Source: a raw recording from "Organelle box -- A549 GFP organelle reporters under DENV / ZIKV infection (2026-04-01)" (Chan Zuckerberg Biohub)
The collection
Live A549 human lung adenocarcinoma cells, each well carrying one GFP-tagged organelle marker (SEC61B, TOMM20, EEA1 or CLTA), were imaged in 3D on a spinning-disk confocal. With the CLTA marker, fields were filmed in two wells each of uninfected, Dengue-virus-infected and Zika-virus-infected cells, so that organelles could be followed over time with and without virus. Nobody chose this field for what it shows; it may be uneventful.

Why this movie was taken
It is one of 17 uninfected control fields for CLTA, from well D2. Left panel: GFP-tagged CLTA, a marker for clathrin-coated vesicles, as a maximum projection that may not span the whole cell depth (gamma 0.7; brightest parts can saturate). Right panel: label-free phase of the same field, one plane, reconstructed from brightfield. No virus was added and no channel reports infection. There are only 4 frames, at 0, 6, 12 and 18 h after the first frame; cells can move, divide or detach unseen between them. Scale 0.352 µm per pixel. Contrast is fixed; bleaching, drift and focus are not corrected. Fields of one well may overlap and are not independent replicates.

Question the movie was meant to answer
In uninfected cells, how do the CLTA-GFP signal, its distribution, and the cells' shape and arrangement compare across 18 h, as a baseline for the infected wells?

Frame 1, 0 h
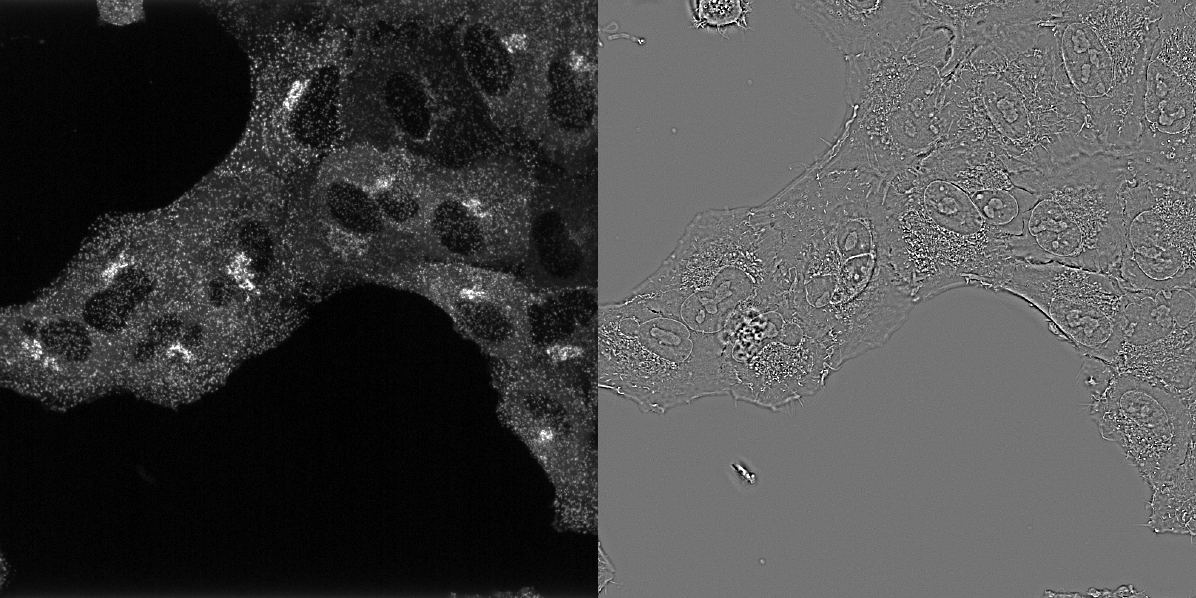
These A549 lung epithelial cells use clathrin to sort membrane cargo. Triskelia of heavy and light chains, including the tagged CLTA, assemble with adaptors into coats that bud vesicles from the plasma membrane, the trans-Golgi network (TGN) and endosomes. Other work shows that surface pits form and uncoat within a minute or so, so frames 6 h apart report the steady-state distribution of clathrin, not single vesicles. Dengue and Zika viruses commonly enter through this route; this virus-free well shows how much clathrin and cell arrangement change without infection.

At the start, both clathrin pools are evident. CLTA puncta stud the cells out to their free margins, probably mostly surface pits and endosomes, while many cells hold a bright cluster against one side of the nucleus, most likely TGN and nearby endosomes. Nuclei exclude the diffuse CLTA pool; puncta across them probably lie on membrane above or below, collapsed together by projection. Diffuse signal differs between neighbours, suggesting unequal expression.

The cells form a flat, spread, subconfluent sheet bordering open space. Several have unequal paired or lobed nuclear profiles, plausible in this aneuploid cancer line, and one contains a cluster of refractile vacuoles beside its nucleus. A rounded cell at the upper edge could be dividing or detaching.

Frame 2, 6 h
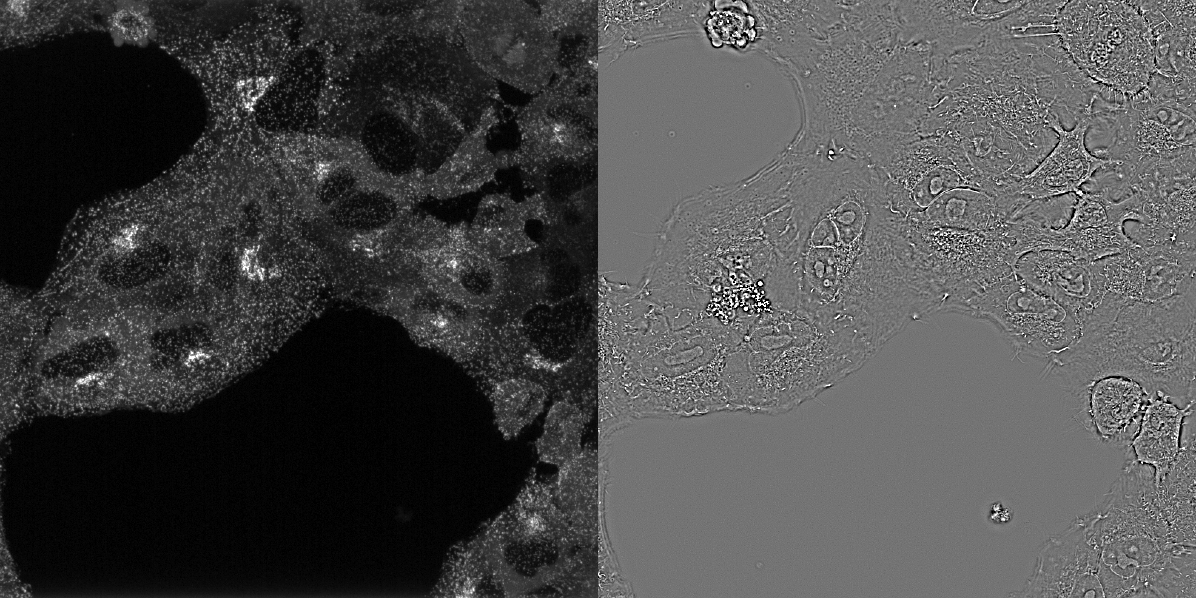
The sheet spreads into both open areas while one cell at the top turns its clathrin over to mitosis. In that broad, rounding cell the juxtanuclear cluster is absent, and CLTA instead forms two diffuse patches facing each other across a dark band. In phase, a chain of granular bodies about 13 µm long, most likely condensed chromosomes, lies along that band and no nuclear outline remains. This arrangement fits a metaphase plate between two half-spindles. Other work shows clathrin on the spindle, where it stabilises kinetochore fibres (PMC2994903).

Elsewhere the two interphase pools persist. The cell beside the upper gap moves toward open space, its free edge and perinuclear cluster advancing together by roughly 12–15 µm; neighbouring clusters do not share that shift, so migration explains it better than drift. The upper gap loses about a third of its visible area and the lower about a fifth.

On the opposite side, gaps open between cells that have become compact, with concave edges and thin attachments. Actomyosin-driven retraction could do this, but so could daughters respreading after an unseen division, especially the compact pair beside the lower gap.

The rounded cell at the upper edge is now lobulated and refractile, favouring death over division. The vacuole-filled cell persists. Division and death without virus both belong in the baseline.

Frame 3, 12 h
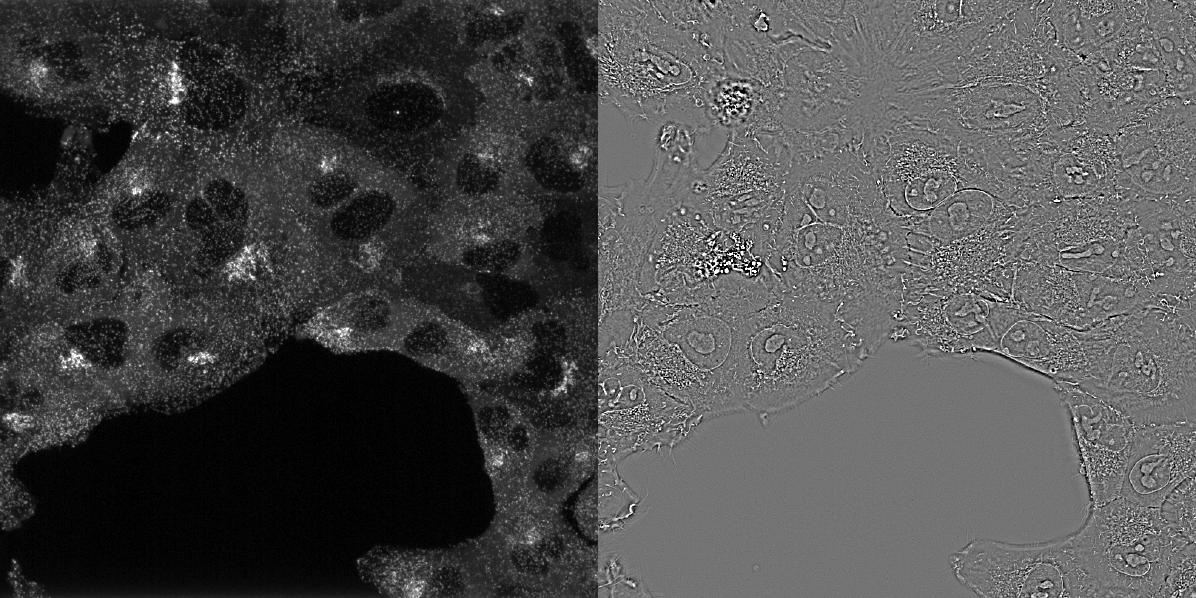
The cells spread and reseal the sheet, reversing the gaps seen at 6 h. Neighbours facing the upper gap advance from several sides and fill more than four-fifths of what remained, probably by lamellipodial crawling. On the opposite side, concave, thinly attached cells give way to a nearly continuous layer. That retraction was therefore temporary, and flat cells beside the lower gap where the compact pair sat fit respreading daughters. At the field's edge, though, one compact cell stands in a small opening of its own. The lower gap narrows more modestly, by about a sixth.

Where the probable metaphase cell lay, flat cells now hold closely spaced nuclei beside a compact CLTA cluster. They are probably its daughters, with nuclei and TGN reassembled, so clathrin appears to return from the spindle to its interphase pools within one 6 h interval; the division itself was not filmed.

CLTA keeps both pools elsewhere: puncta still reach margins, while clusters stay juxtanuclear. The cluster beside a strongly lobed nucleus loosens into a fan, from roughly 90 to 130 µm², probably as its TGN and endosomes spread with the cell.

The vacuole-filled cell persists. Refractile, granular remains near the upper gap, and a small lobulated body in it with dim CLTA, suggest continued low-level death without virus.

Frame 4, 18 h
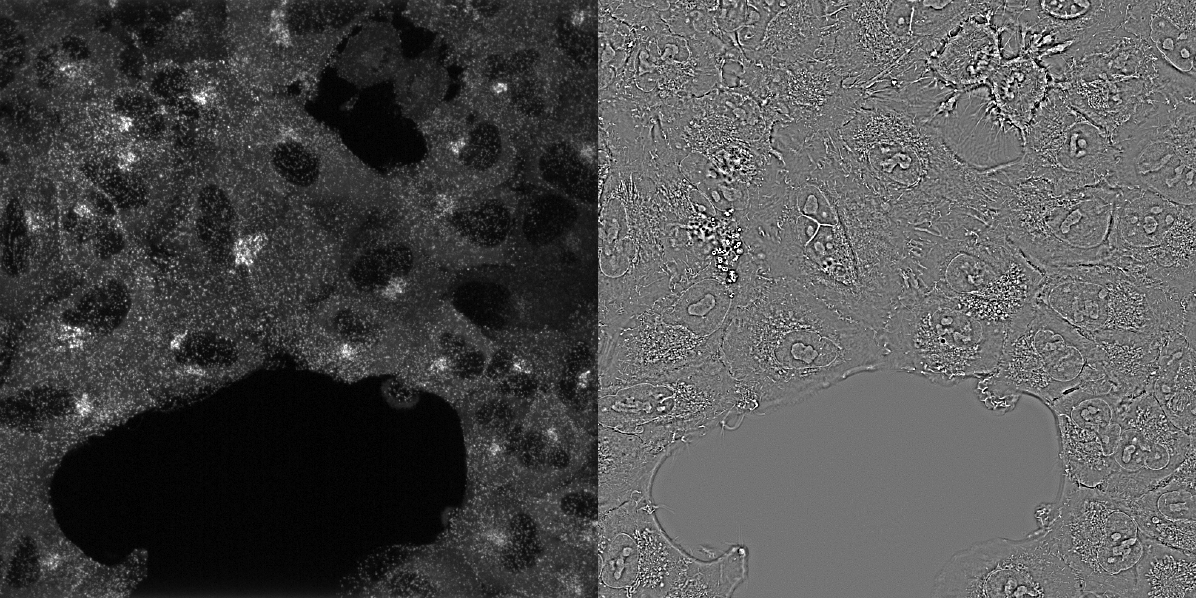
The sheet keeps closing its gaps while another cell divides within it. A new opening surrounds two compact, spiky cells near the top, where a broad, flat, dim cell with a large nucleus lay at 12 h. In phase, each contains one bar of granular material; the two bars run roughly parallel, about 13 µm apart, like sister chromosome sets in late anaphase or telophase. Faint CLTA lies on the outer, poleward side of each bar, as expected if some clathrin remains on the spindle, and neither cell has a juxtanuclear cluster. Mitotic rounding therefore probably opened the gap, leaving spiky retraction attachments to the neighbours. The flat, dim cell is the likely mother, since both daughters are also dim, but the lineage was not followed.

Cells from several sides have covered the rest of the upper gap. The lower gap loses a further fifth of its area, its margin advancing by about 5 µm typically and over 10 µm in places. Its smooth, arced edges could reflect lamellipodial crawling, an actomyosin cable or both; actin is not labelled. Small lobulated bodies on that margin may be dying cells or shed fragments.

The lobed-nucleus cell's loose CLTA fan is compact again, near its 0 h size, beside a nucleus still partitioned into lobes, so cluster shape fluctuates reversibly. Puncta remain abundant throughout the flat cells, and the cell carrying refractile vacuoles appears to persist.

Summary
Clathrin coats gather cargo at the plasma membrane, TGN and endosomes, so CLTA forms two interphase pools: puncta dispersed to the cell margins and clusters beside nuclei. Both pools are present at 0, 6, 12 and 18 h. The 6 h interval shows this steady state, not individual vesicles budding.

Around that stable pattern, the A549 sheet reorganises. At 0 h its cells border two large open areas. By 6 h they advance into both, while several cells on the opposite side become compact and separate. By 12 h those separations have mostly closed and the upper gap is largely filled. By 18 h the upper gap is gone and the lower one is smaller, although a new opening surrounds two compact cells near the top. Migration, spreading and division together drive this closure. Two divisions are probably caught: a metaphase-like cell at 6 h, with CLTA on both sides of a chromosome plate, and a late anaphase or telophase pair inside the new opening at 18 h. Their lineages were not followed between frames. A blebbed cell and refractile remains indicate some death without virus.

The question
Partly answered. All four frames show CLTA puncta throughout flat cells and juxtanuclear clusters in many of them, with the clusters varying in shape between cells and over time. Open space falls from about 48% of the field at 0 h to 38%, 25% and 20%, with more nuclei in view. Local rounding and gaps also arise without virus, at least partly through mitosis. Mean CLTA signal over the cells ends where it began, but puncta become about 16% weaker against their surroundings and about 16% sparser by 18 h. Two other uninfected fields, one from this well and one from D1, show the same direction (10% weaker, 11–14% sparser), so infected wells should be compared with this drift rather than with the 0 h frame alone. Focus, bleaching or thickening of the crowded layer could cause it; it does not establish a change in coat number. These few fields at four times cannot give division or death rates, vesicle dynamics or reliable well-to-well variation.

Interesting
1. In the cell advancing into the upper gap, the CLTA cluster lies on the gap-facing side of the nucleus at 0, 6 and, if it is the same cell, 12 h. This could reflect TGN and centrosome polarity directing membrane traffic forward. Confidence is low to moderate, because clusters elsewhere along free edges vary. Test: film scratch wounds with TGN and centrosome markers, and measure cluster angles.

2. CLTA appears to move onto the mitotic spindle. At 6 h two patches flank a chromosome-like plate; at 18 h fainter CLTA lies poleward of two separated chromosome-like bars. Other work places clathrin, including CLTA, on the spindle (PMC2994903). Confidence is high for mitosis at 6 h and moderate to high at 18 h; the other compact cells at 6 h remain unassigned. Mitotic cells lack juxtanuclear clusters, so they should be excluded before scoring cluster loss in infected wells. Test: image every few minutes with DNA, tubulin and TGN markers.

3. A refractile cluster beside a nucleus persists for 18 h, changing from discrete vacuoles to scattered granules, apparently in one living cell. It could be lipid, swollen lysosomes or engulfed dead-cell material. Confidence is moderate for persistence and low for identity. Test: use lipid and LAMP1 labels, and feed pHrodo-labelled dead cells.

